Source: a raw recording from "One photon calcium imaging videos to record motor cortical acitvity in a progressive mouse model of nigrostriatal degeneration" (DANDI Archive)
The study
The authors repeatedly image primary motor cortex (M1) in MitoPark mice, which progressively lose nigrostriatal dopamine neurons, and in controls at several ages, to ask how cortical activity and skilled movement change as striatal dopamine declines.

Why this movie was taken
It is one of many sessions in that longitudinal collection, not picked for its content. MitoPark mouse ncb2696, 16-week age point, moves freely in a reach-to-grasp session; no reach times are given. Virally delivered CaMKII-GCaMP6f (brighter as calcium rises) labels excitatory neurons, listed as layer 5 corticospinal cells, viewed from the side through a prism lens with a head-mounted one-photon microscope. Left: fluorescence with out-of-focus glow; any blood vessels look dark. Right: local dF/F minus its 25 px blur, zeroed at each pixel's 25th percentile, from -0.8% (black) to +10.2% (white); this removes field-wide changes, and vessel edges may show with motion or width changes. A 59.45 s excerpt from a much longer recording: 20 Hz raw, 7 frames averaged, so about 0.35 s per frame. No motion or bleaching correction was applied here; contrast is fixed within this movie. Scale unknown; the view may be rotated or mirrored.

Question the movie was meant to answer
Which spots in the M1 field change in brightness, when, how often, and do they change together or separately?

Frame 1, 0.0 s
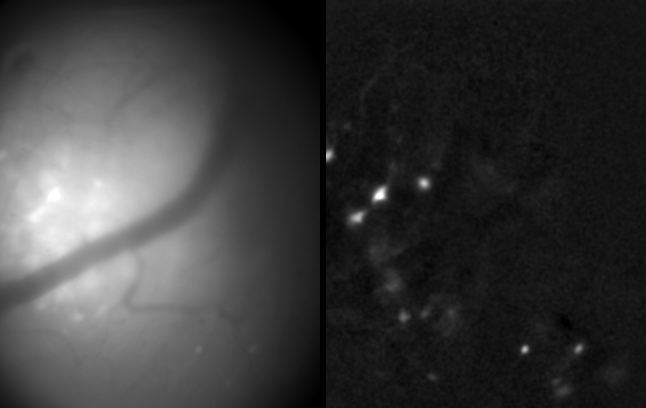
The excitatory neurons in this motor cortex field are mostly quiet, with a sparse subset already holding raised calcium. Listed as layer 5 corticospinal cells, they send axons to the spinal cord and help shape skilled forelimb movement. When such a cell fires, voltage-gated channels admit calcium and GCaMP6f binds it and brightens. The signal outlasts the spikes, fading over a fraction of a second after brief firing but more slowly where indicator expression is long or strong (shown for GCaMP6m in mouse cortex, PMC9699699), so each 0.35 s frame blends many possible spikes. In MitoPark mice, mitochondrial failure in dopamine neurons gradually starves the striatum of dopamine, and basal ganglia output reaches M1 largely through thalamus. The recording can show how often these cells are active and whether they act together at 16 weeks, though one session cannot isolate dopamine's effect.

A large blood vessel, dark because haemoglobin absorbs light, crosses the labelled tissue and gives off a finer branch. Four compact sources, probably somata, are strongly active on the more fluorescent side of it; weaker ones lie across the vessel, with two small sharp sources farther off near the fine branch. Diffuse patches are probably deeper cells or neuropil. These sources are elevated above their own low levels simultaneously, but one frame cannot show whether they fired together or are decaying from separate events.

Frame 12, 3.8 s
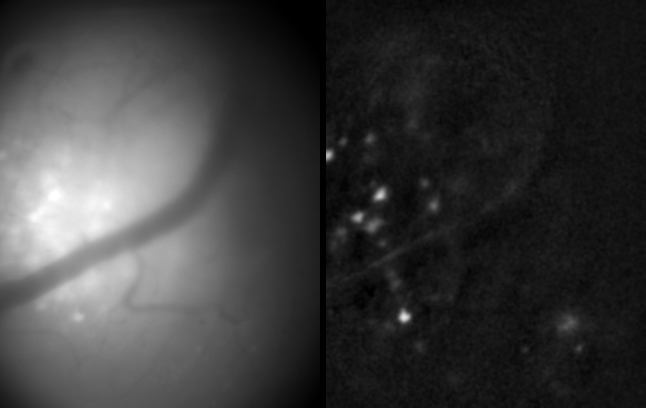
Activity passes from one subset of neurons to another rather than the whole field firing together. The isolated soma on the more fluorescent side of the vessel and the far pair near the fine branch fade over about 4 s, one of that pair almost completely. Their declines are smooth and close to exponential, with time constants of about 2 s in one and longer in the others. That is the shape expected if spiking has largely stopped and calcium and indicator clear slowly; a gradual fall in firing rate could look similar, but nothing here requires it.

The neighbouring bright pair dims less and partly recovers, suggesting renewed spiking, and a cell at the field's edge rises again at 1.4 and 3.1 s. Across the vessel, one cell fades by about 2.4 s, then climbs within about 1 s to its strongest level by 3.8 s. Several cells near the bright pair also join between about 2.8 and 3.5 s, so this second wave is loosely clustered in time, perhaps through shared input, though no behaviour is marked here to link it to.

Diffuse patches rise and fall on their own schedules, consistent with deeper cells or neuropil. The line along the vessel edge is probably motion or a width change, not neuronal calcium.

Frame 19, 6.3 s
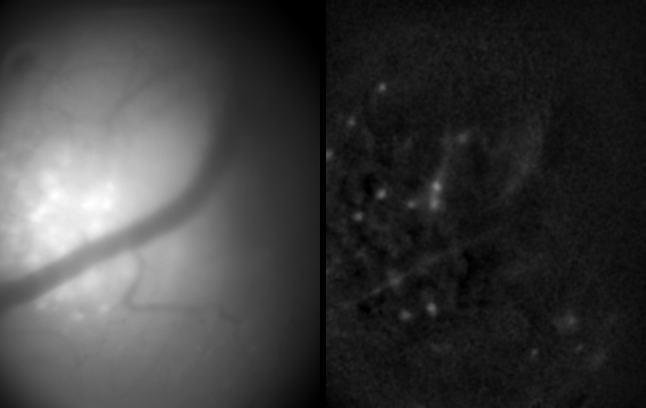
The second wave of activity dies down while a different set of neurons takes over. The strongest cell across the vessel loses calcium from 3.8 s with a time constant near 1.5 s, as expected from slow clearance once spiking stops. The bright pair separates: one cell declines throughout, while its partner is topped up until about 5.2 s and only then falls, so the two are not driven alike.

Two more sources appear in turn beside the cell across the vessel. The first rises at about 4.2 s and fades by 6.3 s; a second, lying a little farther on, switches on from about 5.2 s and is the brighter by 6.3 s. Even adjacent cells therefore follow separate time courses.

From about 5.2 s, activity builds nearer the vessel's bend: one source that had faded by 4.9 s brightens again, and a new one joins beside it. A faint streak links them to a third, weaker source. It could be a calcium-filled dendrite, since a prism view can show apical dendrites lengthwise, or blur from overlapping cells. Two small sources farther from the vessel also emerge between about 5.6 and 6.3 s, making this a loosely timed recruitment. Dark speckling at 6.3 s comes with a slight tissue shift, so the faintest changes there are uncertain.

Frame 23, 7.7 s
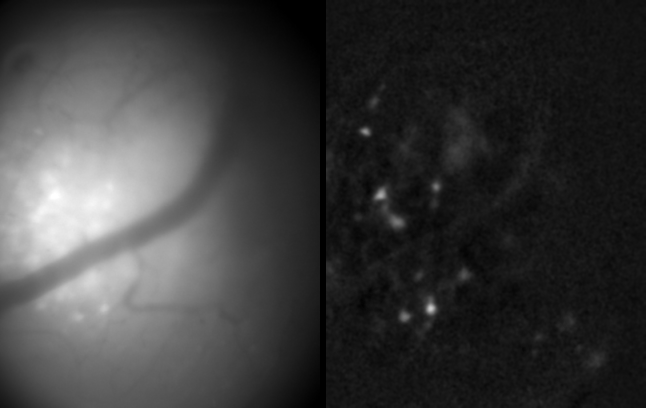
The active set of neurons turns over again, in staggered steps rather than one burst. Near the vessel's bend, the lower cell of the pair is already losing calcium by 6.6 s, while the upper one peaks around 6.6 to 7.0 s and declines over the next second. Meanwhile a lone cell far from the vessel switches on at 6.6 s, peaks around 7.0 to 7.3 s and starts to fade. Across the vessel, one neuron gains calcium at every step and is near its strongest by 7.7 s, probably through continued spiking, but its neighbour nearly goes quiet before returning at 7.7 s, so their activity is only partly shared.

On the more fluorescent side a dim source rises at 7.3 s. Beside it, the stronger cell of the bright pair seen at the start, which had been fading, fires again at 7.7 s and roughly doubles its signal in one frame. So a cell that looked finished was only between bouts. A faint bridge between these two could be a process or overlapping blur. Two weak sources also emerge across the vessel, so recruitment spans both sides.

The streak near the bend gives way to a broad diffuse glow that persists as the cells fade, which weakens the dendrite reading and suggests out-of-focus cells or neuropil.

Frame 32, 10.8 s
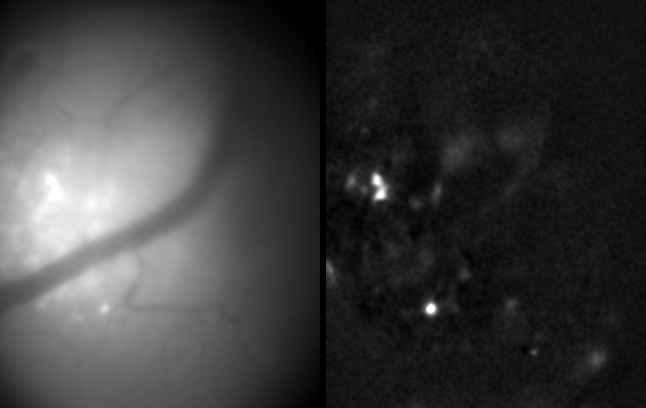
Activity narrows onto a few strongly firing neurons while most of the previous set falls silent. Across the vessel, one cell keeps gaining calcium and is brighter by 10.1 s. GCaMP6f would have faded over these seconds without new calcium entry, so the cell is probably spiking repeatedly. Its neighbour gets one more boost at about 8.0 s, then loses calcium and is nearly quiet by 10.8 s, so their activity separates again.

On the other side, the cell of the original bright pair that fired again at 7.7 s gains further calcium at about 8.8 s and once more by 10.8 s. A cell touching it emerges at about 8.8 s and matches it by about 10.1 s. This staggered start suggests two somata, perhaps sharing some input. The dim neighbour seen at 7.3 to 7.7 s fades as the first cell brightens, which weakens the idea that a process joined them.

The lone cell and the upper cell near the bend fade smoothly, as calcium clears after a bout. Weaker sources join around the pair by 10.5 to 10.8 s, hinting at local recruitment. The vessel-edge line comes and goes with small tissue shifts, so movement is the likelier cause than a change of width.

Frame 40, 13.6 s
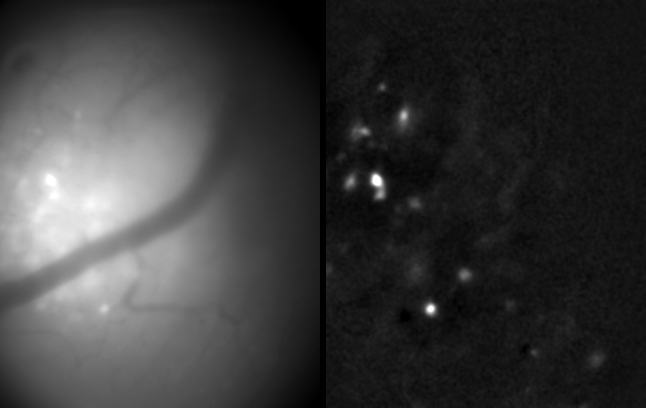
A new local group of neurons becomes active while earlier cells either keep firing or begin to clear their calcium. Farther from the vessel than the bright pair, an elongated source appears faintly at 11.5 to 11.9 s and sharpens to its strongest by 13.6 s. A small source joins by 12.6 s and a two-lobed one, perhaps two cells, by 13.3 s. This staggered build-up could reflect partly shared input, but it shows no tight synchrony. A diffuse tail beside the elongated source at 12.2 to 12.6 s could be dendrite or out-of-focus neuropil.

Within the pair, the upper cell stays high while the lower one loses calcium from about 12.2 s, supporting two separately driven somata. Across the vessel, the strongest cell looks constant at display saturation, but its raw fluorescence peaks at about 12.6 s and has begun to fall by 13.3 to 13.6 s, so its long run of spiking has probably just ended. A cell nearer the vessel brightens at 11.2 s, dims, then brightens more by 13.3 s, consistent with two bouts of firing.

The diffuse patches near the bend fade by 13.3 s.

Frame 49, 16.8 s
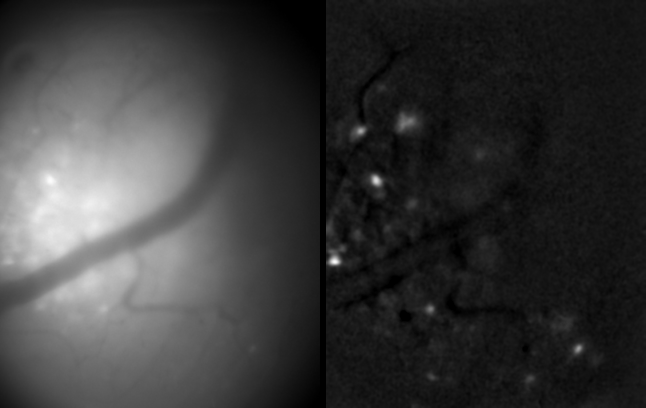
The population hands activity over again: cells that had been firing for seconds lose their calcium while others are recruited on both sides of the vessel. Across the vessel, the strongest neuron keeps declining and is weak by 16.8 s, along a smooth exponential with a time constant near 3 s. The upper cell of the bright pair also dims until 16.8 s. Slow clearance after spiking ends would give this shape, so the declines need not mean that firing tapered. The neighbour nearer the vessel, boosted again at about 14.7 to 15.0 s, clears much faster, so decay differs between cells.

Near the far end of the fine branch, one cell appears by 14.3 to 14.7 s and strengthens to about 16.4 s; a second joins by 15.4 s but weakens. The elongated source gives way to a broader glow beside it, perhaps another, out-of-focus cell. A source at the field's edge near the vessel fires at 15.0 s and again, more strongly, at 16.4 to 16.8 s.

At 15.4 to 15.7 s the tissue shifts slightly and embossed texture appears; small vessels then darken, and the large vessel at 16.8 s. Movement or refocusing is the simplest cause, so faint late brightness changes are less certain.

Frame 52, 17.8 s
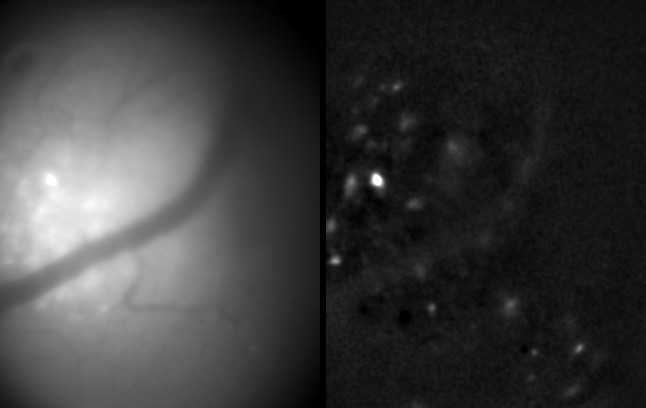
One neuron on the more fluorescent side of the vessel, probably the upper cell of the earlier pair, fires harder while others around it start or stop. Its calcium climbs at each step from 16.8 to 17.8 s, enough to stand out in the raw fluorescence. That suggests renewed, accumulating spiking that interrupts its earlier decline, though its centre is now near display saturation. An elongated neighbour becomes clear at 17.5 s and strengthens by 17.8 s, so the two overlap but start separately.

The field-edge cell, by contrast, loses calcium over about 1 s, consistent with a brief burst ending. Two cells farther from the vessel also taper. A diffuse source appears at 17.1 s, probably out of focus, and another near the fine branch builds from 17.5 s, so recruitment still spans both sides.

The vessel darkening largely clears by 17.1 s, favouring brief movement or refocusing over sustained widening; the growth seen after that is more trustworthy.

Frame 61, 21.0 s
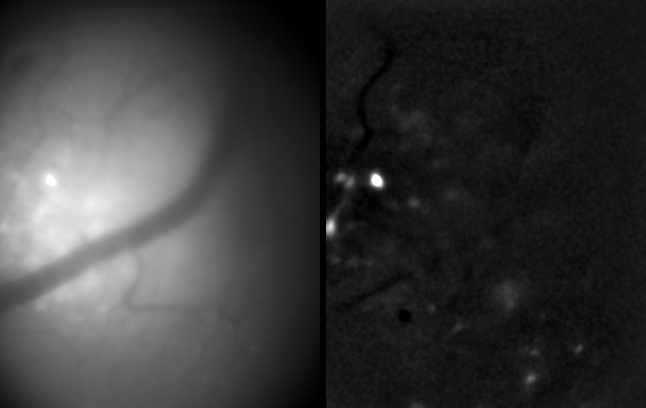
Activity narrows onto a small cluster beside the strongest neuron. Its centre is at display saturation throughout, but its unsaturated margin keeps gaining signal until about 19.9 s and is falling by 20.6 to 21.0 s, so spiking probably continued for about 3 s and then stopped or eased. Its elongated neighbour and a field-edge source both stay active and become linked by a thin, straight process, clear by 18.5 s and still there at 21.0 s. That persistence favours a calcium-filled dendrite, but the two sources do not share every bout: the field-edge source jumps at 20.3 s while the elongated one is already fading. Two cells crossed by a neurite are therefore likelier than one cell. A small source joins beside the elongated one by 19.6 s.

Cells farther from the large vessel quieten by 19.6 s, while a cell near the strongest one fades and rebrightens by 20.3 s. Across the vessel, a compact spot stays below its usual low level, probably a frequently active neuron now silent.

A small vessel darkens from 18.9 s and is darkest at 21.0 s. It does not follow the small sideways shifts of the tissue, so dilation or more red cells, possibly activity-driven, is possible, though a focus shift remains possible too.

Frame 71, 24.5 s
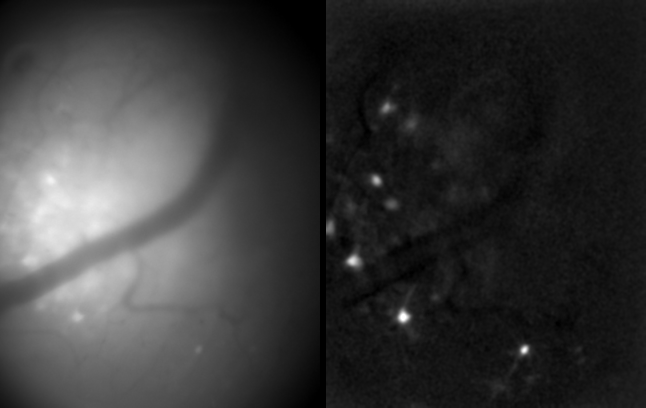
The strongest neuron's calcium clears while a silent one across the vessel switches on. The first leaves display saturation by about 23.4 s and keeps falling along a smooth exponential with a time constant near 2.8 s. Its margin has been fading since about 20 s, so the late drop is probably clearance after spiking rather than a slow taper. The compact spot that was below its usual level at 21.0 s recovers by 22.4 s, brightens by 23.4 s and reaches saturation at 24.5 s, still rising. This supports the earlier reading of a frequently active neuron that had paused. A thin process runs from it toward the vessel, probably a calcium-filled dendrite.

At 21.0 to 21.7 s several scattered cells step up within about a second: the cell beside the strongest one, a small one near the elongated source, one nearer the vessel, and a far neuron that had been below its usual level. The near-vessel and far cells dim, then fire harder by 24.5 s, consistent with two bouts.

The elongated source fades well before the field-edge source, and their link goes too, favouring two cells over one. The small vessel's darkening lifts only partly at 22.4 to 23.1 s and persists to 24.5 s; lasting about 6 s in all, it could be dilation or extra blood as well as refocusing.

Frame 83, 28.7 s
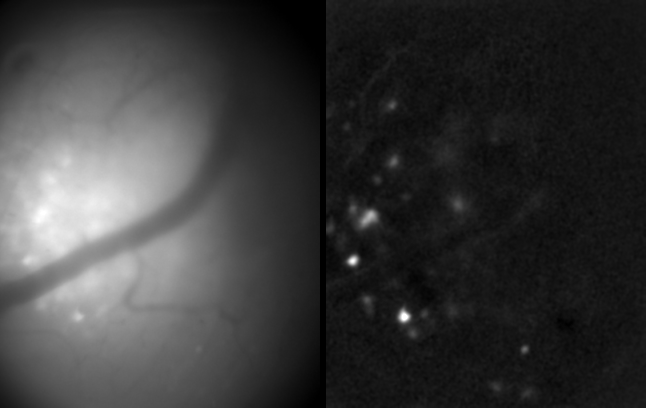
Two neurons keep firing while others around them switch on and off in turn. Across the vessel, the strongest cell stays at display saturation, but its raw fluorescence climbs to about 25.9 s, sags by about a third by 27.3 s, then rises again by 28.3 s, so it fires at least two bouts. Its process loses about two thirds of its signal by 27.3 s and partly returns with the second bout. That return argues against a simple loss of focus and fits dendritic calcium clearing faster than somatic calcium. Around it, one small source joins at 25.2 s, another by 25.9 s and a third by 26.6 to 27.3 s, a staggered local recruitment.

The cell nearest the vessel on the other side strengthens by 25.9 s, eases, then fires again at 28.3 s. The earlier dominant neuron nearly goes quiet, while an elongated source appears at 27.3 s and climbs to 28.7 s as its neighbour dims. The far neuron and its process lose more than a third of their signal by 25.9 s, then fade more slowly, as after a bout of spiking.

Near the bend, a diffuse glow gives way to a more compact source by 26.6 to 28.0 s, suggesting neuropil or deeper cells, then probably a soma. The small vessel's darkening clears by 25.9 s.

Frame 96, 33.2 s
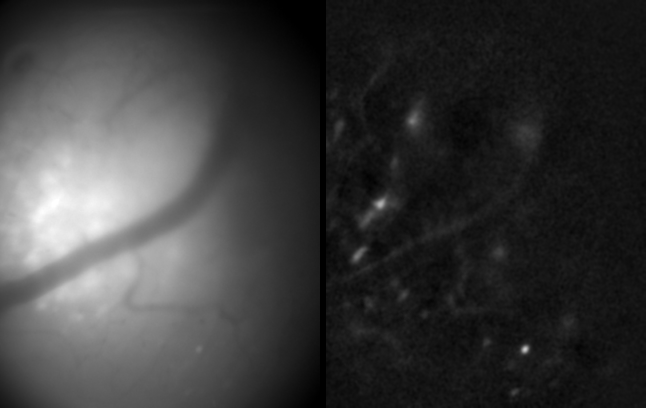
The two neurons that had carried this bout fade separately while activity moves to other cells. Across the vessel, the strongest cell loses calcium from 28.7 s and is no longer distinct by 32.5 s. Its time constant, about 1.6 s, is close to that of its earlier declines, so its spiking probably ended near the start and the rest is clearance. Among its neighbours, a weak source brightens around 29.7 s, and two others rise sharply at 31.8 to 32.5 s and fade within a second, as after brief firing.

On the other side, the soma nearest the vessel dims as an elongated source emerges beside it from about 29.7 s and outlasts it; this could be its dendrite or an overlapping cell. Beyond the fine branch, one neuron jumps by 30.8 s and stays bright to 32.2 s, suggesting repeated spiking. Another lies farther from the vessel and appears by 32.2 to 32.5 s, and a compact source strengthens at the end of the elongated cluster at 33.2 s.

The source near the bend broadens, splits and fades, weakening my soma reading. Vessels darken, then their edges brighten from 31.8 s as the tissue shifts slightly, so movement is likely and faint signals beside them are uncertain.

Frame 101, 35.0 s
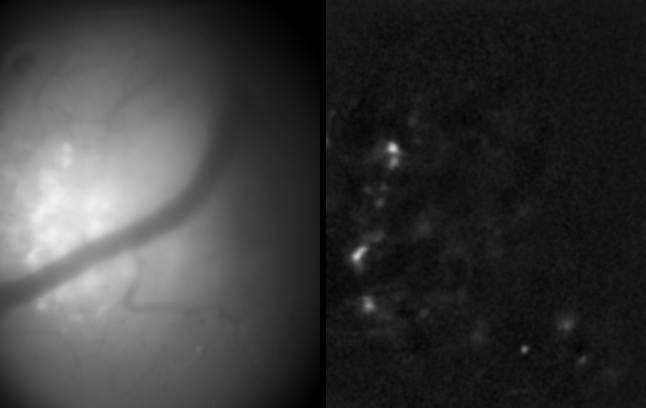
A brief lull gives way to a staggered recruitment on both sides of the large vessel. By 34.3 s the compact source in the elongated cluster has lost over half of its calcium, two dim neighbours have appeared at 33.9 s, and the glow near the bend is nearly gone. Three groups then switch on in turn: a stacked pair farther from the vessel, probably two somata, starts at 34.3 s; a cell across the vessel follows at about 34.6 s; and the short source nearest the vessel, which had dimmed, fires again by 34.6 to 35.0 s. All climb to 35.0 s. Shared input could place them within about 0.7 s, but with so many cells starting bouts independently, a coincidence this loose is expected by chance. Frame averaging also hides spike order.

Other cells do not follow. The neuron beyond the fine branch fades along a smooth curve with a time constant near 2 s, as calcium clears after its bout, while two sources near it strengthen.

Both edges of the large vessel and the fine branch stand out at 33.6 s, when the tissue shifts sideways, and clear by 34.3 s as it returns, favouring brief movement over slower diameter change. The later rises are therefore more trustworthy.

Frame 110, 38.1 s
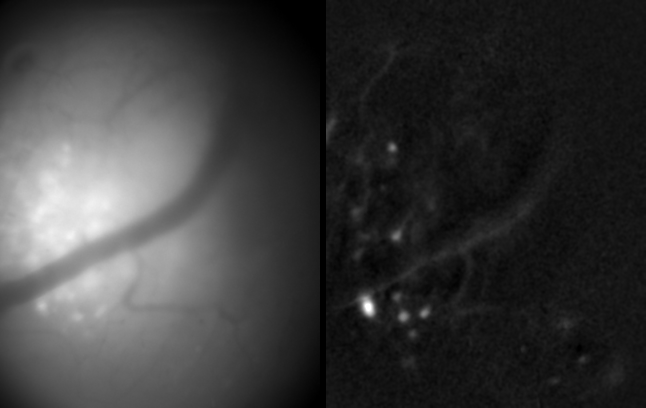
The three groups that rose close together by 35.0 s now part ways, so any common input was brief. The upper cell of the stacked pair peaks around 35.3 to 35.7 s, then loses calcium smoothly, with a time constant near 3 s; the short source nearest the vessel falls faster. Both look like clearance after a bout. The cell across the vessel instead climbs in steps to near display saturation by 37.1 s, consistent with accumulating spikes.

Around it, recruitment is local. A compact spot below its usual level at 36.0 to 36.4 s becomes an active source by 37.1 s and strengthens to 38.1 s, probably another regularly active neuron ending a pause. Neighbours join within about a second. Two far neurons beyond the fine branch rise by 35.7 to 36.0 s and fade by 37.8 s, as after short bursts. By 37.8 s another cell near the vessel appears with a thin process, probably a dendrite.

The large vessel and its branches lighten gradually from 35.7 s. Its width hardly changes, and a dark margin along it favours movement or refocusing over narrowing; refocusing may also sharpen nearby cells.

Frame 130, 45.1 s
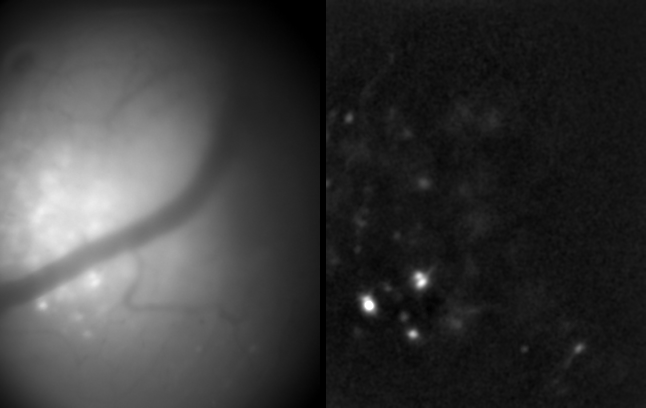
The strongest cell across the vessel looks constant at display saturation for most of these 7 s, but its raw fluorescence shows separate bouts: it sags by 39.2 s, surges to about 40.9 s, declines to about 43 s, then surges again to its highest level at about 44.8 s. It is therefore firing repeatedly, with its slow decay bridging the gaps. Its neighbours keep separate schedules. The middle one peaks at 38.8 and 42.7 s; the cell beside it is weak at 39.2 s and bright at 40.6 s. A third, farther from the vessel, climbs to its peak at about 44.1 to 44.4 s. Such staggering among adjacent cells argues against one shared drive.

On the other side, two neighbouring sources rise together by 39.9 to 40.6 s, with parallel streaks, probably dendrites, then fade over several seconds. Between 44.1 and 45.1 s a two-lobed source with a process, perhaps two overlapping somata, switches on across the vessel and shows even in raw fluorescence, implying strong firing.

Beyond the fine branch, one neuron fires at 41.6 to 42.3 s. A nearby spot below its usual level through 42.7 s recovers by 44.1 s and becomes a bright cell with a process, another regularly active neuron ending a pause. The vessel outline clears by 39.2 s, favouring movement or refocusing.

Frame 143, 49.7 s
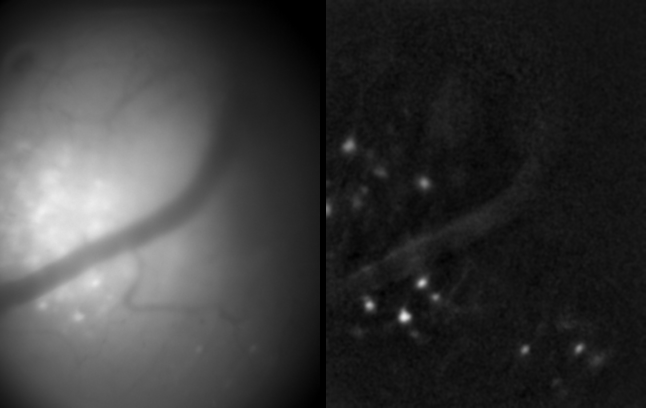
The dominant neuron across the vessel fades, and firing passes to its neighbours one at a time. It leaves display saturation and loses calcium along one smooth exponential with a time constant near 5 s. The same cell also declined slowly after its earlier surges, so this is probably its own slow clearance after the 44.8 s surge rather than tapering spiking. The two-lobed source splits: both lobes dim by 45.8 s, then the lower one alone rebrightens from 46.5 s and stays active, which strengthens the reading of two overlapping somata. The middle neighbour has a small bout at 47.6 to 47.9 s, then climbs from 49.0 to 49.7 s, even in raw fluorescence, while the nearby two-lobed source's active lobe eases.

On the other side, one soma flickers through repeated bouts while another builds from about 46.5 s and stays high. A third peaks briefly at about 48.6 to 49.0 s.

Beyond the fine branch, a second source brightens at 47.2 to 47.6 s at the other end of the neuron's process, then fades, so it may be a separate cell. Another source there jumps at 49.7 s.

The large vessel lightens from about 47.6 s, while its width barely changes, so a small shift, refocusing or less blood is likelier than narrowing.

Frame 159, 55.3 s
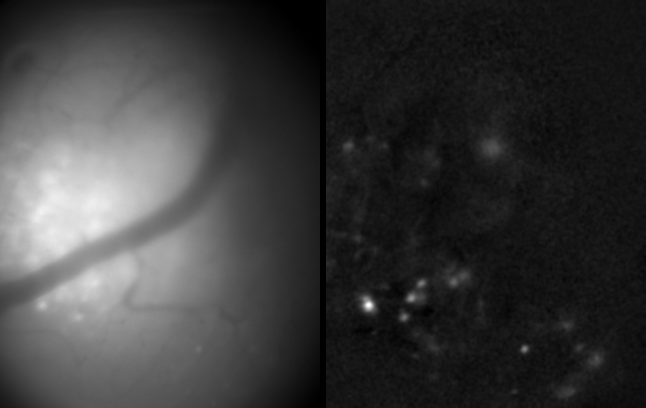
Firing keeps passing between neighbours across the vessel. The middle cell fires again at about 50.4 and 52.5 s, then loses calcium with a time constant near 1.5 s, its usual decay, and is weak by 55.3 s; its spiking probably ended soon after 52.8 s. The cell nearest the vessel dips at 50.7 s and brightens sharply by 51.4 s, a fresh bout, then clears. The neuron that had dominated until 45 s keeps fading to 51.8 s, then fires again from 52.1 s, reaches saturation by 53.2 s and is easing by 55.3 s. These offsets continue to argue against one shared drive.

Beyond the fine branch, one neuron fires at 50.0 to 50.4 s and again at 51.4 s, peaking by about 52.5 s before declining, while another appears at 52.1 s and fades within about 2 s.

On the more fluorescent side, one soma fades slowly, another dims and fires again at 53.5 s, and small neighbours join from 52.1 s. A curved strand there could be a dendrite or a small vessel edge.

By 55.3 s many sources are weak, while a diffuse source near the bend and a cluster across the vessel emerge. Dark fringes beside cells suggest slight movement or refocusing, so the faintest of these changes are uncertain.

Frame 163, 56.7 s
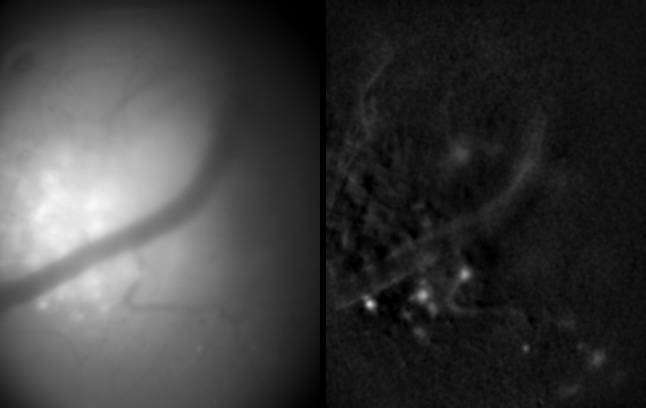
Activity is still changing hands cell by cell across the vessel. The former dominant neuron, which fired again at 52 s, loses calcium gradually through 56.7 s at its own slow rate, so its spiking has probably stopped or nearly so. Beside the fine branch, the cluster that emerged at 55.3 s fades by 56.0 s; one compact source there then jumps at 56.3 s and strengthens to 56.7 s, consistent with a fresh burst in one cell. It rises before the branch outline becomes prominent, which favours real calcium over movement. In the neighbouring group, one cell strengthens by 56.3 to 56.7 s as the lowest fades.

Near the bend, one diffuse source dims while another appears beside it at 56.0 s and weakens by 56.7 s, suggesting separately active deeper cells or neuropil patches.

By 56.7 s the large vessel, fine branch and small vessels all lighten together, just as the whole tissue shifts sideways and embossed texture appears. Movement is therefore the likely cause rather than reduced blood content, and faint changes on the more fluorescent side are unreliable.

